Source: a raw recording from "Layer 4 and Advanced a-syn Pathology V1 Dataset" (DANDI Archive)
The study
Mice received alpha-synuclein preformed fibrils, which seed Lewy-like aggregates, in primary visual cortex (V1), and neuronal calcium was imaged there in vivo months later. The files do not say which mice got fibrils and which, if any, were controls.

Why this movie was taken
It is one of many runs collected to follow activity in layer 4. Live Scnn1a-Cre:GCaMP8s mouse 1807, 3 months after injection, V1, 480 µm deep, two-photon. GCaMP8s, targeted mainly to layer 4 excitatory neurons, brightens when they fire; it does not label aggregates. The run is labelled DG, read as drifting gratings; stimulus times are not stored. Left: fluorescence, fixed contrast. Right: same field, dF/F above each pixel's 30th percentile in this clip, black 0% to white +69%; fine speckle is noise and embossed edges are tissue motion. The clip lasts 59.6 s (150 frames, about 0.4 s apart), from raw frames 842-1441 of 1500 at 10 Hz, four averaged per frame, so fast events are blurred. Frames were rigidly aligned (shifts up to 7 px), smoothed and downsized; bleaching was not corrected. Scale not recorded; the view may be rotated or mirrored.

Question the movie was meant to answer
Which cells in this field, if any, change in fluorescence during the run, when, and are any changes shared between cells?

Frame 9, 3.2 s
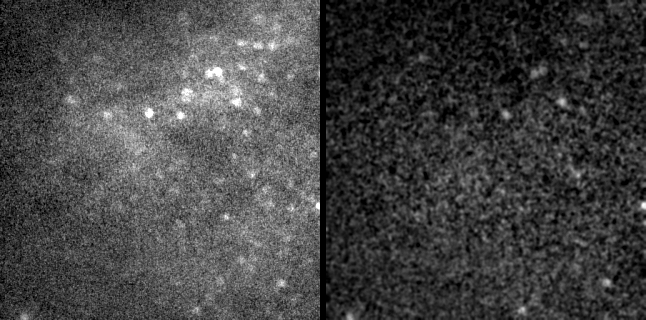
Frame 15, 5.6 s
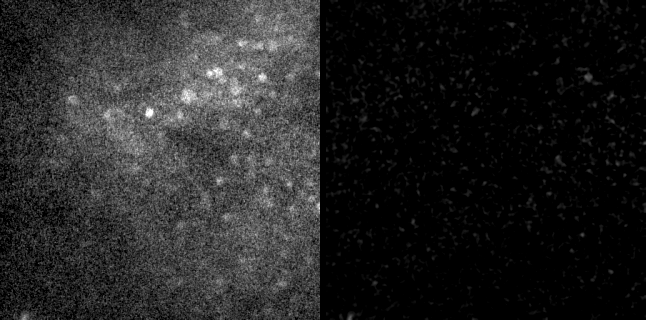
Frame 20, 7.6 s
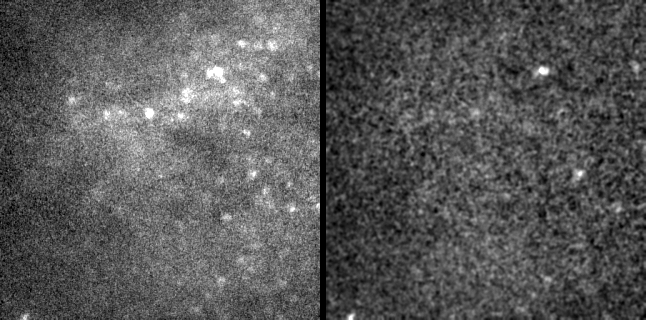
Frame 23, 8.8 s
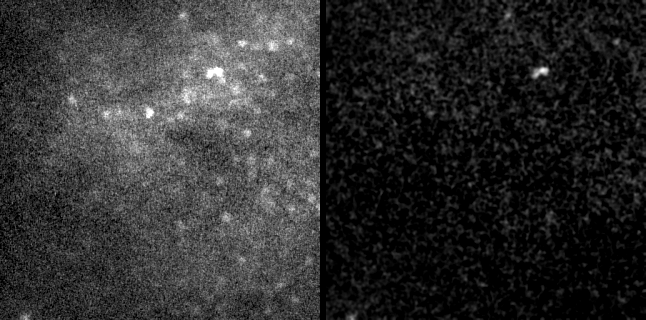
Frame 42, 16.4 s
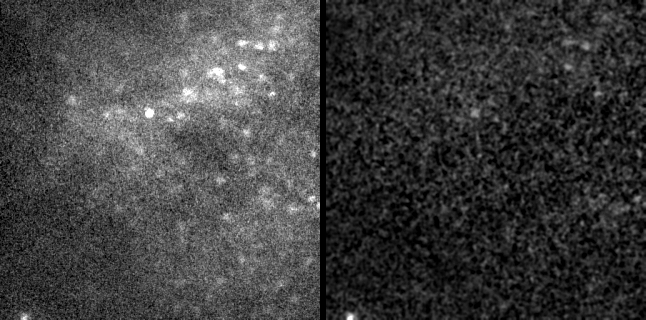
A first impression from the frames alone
The field-wide swing may have a consistent direction: tissue beyond the dim patch leads and the dense band lags. Frames: while the background rises (3.2, 7.6, 34.0, 47.6, 57.6 s), dF/F tends to be stronger beyond the dim patch or in sparse tissue. While it falls (16.8, 40.8, 44.8, 48.8, 53.6 s), the glow lingers in the dense band. Separate notes recorded parts of this (33.2, 43.2, 48.8, 53.6 s) but never as one pattern. Inference: a purely global gain or light change would have one phase everywhere. A lag could come from an instantaneous field-wide component plus slower GCaMP8s neuropil calcium in labelled tissue, from input moving across retinotopic space, or from a spreading cortical wave or vascular change. Row-by-row scanning within each 0.1 s raw frame could also produce a small lag in the same direction, and low counts exaggerate speckle in dim tissue. The ordering comes from viewing a subset of frames, so it is suggestive only.

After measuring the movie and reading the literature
One side of the field brightens slightly earlier
In this one recording of a mouse's visual cortex, the brightening and dimming of the whole field about every 4 seconds ran roughly a quarter of a second earlier at the lower edge of the picture than at the upper edge, in 13 of 15 cycles; how densely the tissue is labelled does not explain it, and part of it may come from the microscope scanning line by line.

The weakest point comes first. The recording was scanned line by line at 10 Hz, and the direction is not stored. If it ran from top to bottom, 0.1 s of the measured lag is instrumental, and what remains, 0.16 s, is not significant against a spatially structured null (p=0.093). A neighbouring run of the same mouse shows no such row gradient.

What is seen: the neuropil of the whole field swings by about 6% with a sharp 0.25 Hz peak, in proportion to local fluorescence, as expected of indicator signal and unlike added monitor light. With somata masked, delay changes smoothly down the picture, -0.26 s per field height, bottom first. The order held in 13 of 15 cycles, or 14 of 15 with a simpler measure; the clip's halves agree (r=0.91), and none of 1000 surrogates matched it before the scan allowance. So the reader's direction is right.

The reader's contrast of dense and sparse tissue is not. Sparse upper-left tissue lags more than the dense upper-right band, and within rows brighter tiles slightly lead (r=-0.37). One other movie shows denser tiles lagging and another shows them leading.

Across the five other movies, one has the same row direction weakly, one the opposite, and three none. There is no general rule here.

My preferred explanation, at about 0.5, is that layer 4 responses in this field differ in time course with position, perhaps along the visual map. Somata carry the same order, more weakly after neuropil subtraction (31 of 48 usable, r=-0.46). Several measurements resist a simple version. The part of the signal not locked to 4 s has the same gradient. A slower, more sustained upper response fits slightly better than a pure shift (R2 0.766 against 0.743), and one sharp peak is simultaneous in all bands. Motion may account for about a fifth. That 4 s is the grating schedule, and that the axis is retinotopic, is inference: no stimulus times or map exist. Treatment is unknown, so nothing ties this to synuclein.

No source paper was found. The nearest opened paper reports coherent grating-driven neuropil in mouse V1, without a delay gradient in the passages read; a fixed-direction phase gradient under full-field gratings is known in cat. What is left is a small timing gradient in one clip. Raw 10 Hz frames with scan direction, stimulus times and a map would settle it.

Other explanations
1. Scan time plus chance alignment of an independent top-bottom component (about 0.25). For: p=0.093 after the worst-case 0.1 s allowance; sister run negative. Against: 13/15 cycles; both halves; the other five movies show no shared negative offset (+0.05, -0.07, +0.03, -0.07, +0.32), though their true gradients are unknown. Scan time ALONE cannot give 0.26 s (about 0.02).
2. Slower GCaMP or neuropil signal in densely labelled tissue (about 0.03). Against: density lag absent or reversed in the main clip. For: in mouse 1420 denser tiles lag (0.037 s per SD, interval 0.023 to 0.075), but in mouse 1807 at 4 months they lead (-0.024 to -0.008). No consistent sign. Slower upper response unrelated to density is allowed.
3. Light or gain change (about 0.02 for the lag): one phase everywhere expected, not seen.
4. Motion or focus (about 0.08): regressing residual shifts and image similarity reduces the top-bottom lag from 0.22 to 0.17 s, so about a fifth may be motion; focus and tilt are not fully testable.
5. Spontaneous travelling wave or vascular change (about 0.10): the unlocked part shares the direction; pure delay fits poorly.

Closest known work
Nearest opened: PMC5519560. Mouse V1 layer 2/3 neuropil responds reliably to moving gratings and is coherent over at least 200 um, correlation falling gently with distance. Same: grating-driven, field-wide neuropil. Differs: layer 2/3; no delay gradient in the passages read. What is left as new: a sub-frame delay gradient in layer 4, in one clip, cause untested.
PMC3405032 (opened): cat, full-field contrast-reversing gratings evoke LFP waves from area 18 to 17 in a direction independent of orientation. Same: fixed-direction phase gradient. Differs: cat, LFP, several Hz.
PMC9376099 (opened): awake mouse, flashes evoke 3-6 and 30-50 Hz waves. Differs: much faster, hemispheric, LFP.
PMC8643497 (opened): fibril-seeded mice, S1 activity and whisking-related correlation raised. Differs: no spatial phase; treatment here unknown.
PMC7366664 (abstract only): retinotopically asymmetric coherent-motion responses in mouse visual cortex. Differs: the abstract does not mention timing.

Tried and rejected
Density as the cause. Additive light. Scan time as the full cause, although it cannot be rejected as a part. In-plane motion as the main cause. Late bright episode as sole source: 0-47 s alone gives -0.295 s per field. Four-frame averaging applies equally to all tiles, so it cannot create a spatial order, but it blurs fast events and hides sub-frame timing (inference). Rigid alignment: shifts of up to 7 px change row time by about 2% of a scan (inference). Excerpting: 60 of 150 s; halves agree but the rest is unseen. Display clipping: tiles with over 2% floor pixels were dropped from a check on. Per-cycle 1 Hz phase for grating drift: inconclusive, no positive control. The first positive control (residual rolled by exactly four cycles) kept the real lag and was replaced in a check. A check failed on a software argument and was rerun as a check.

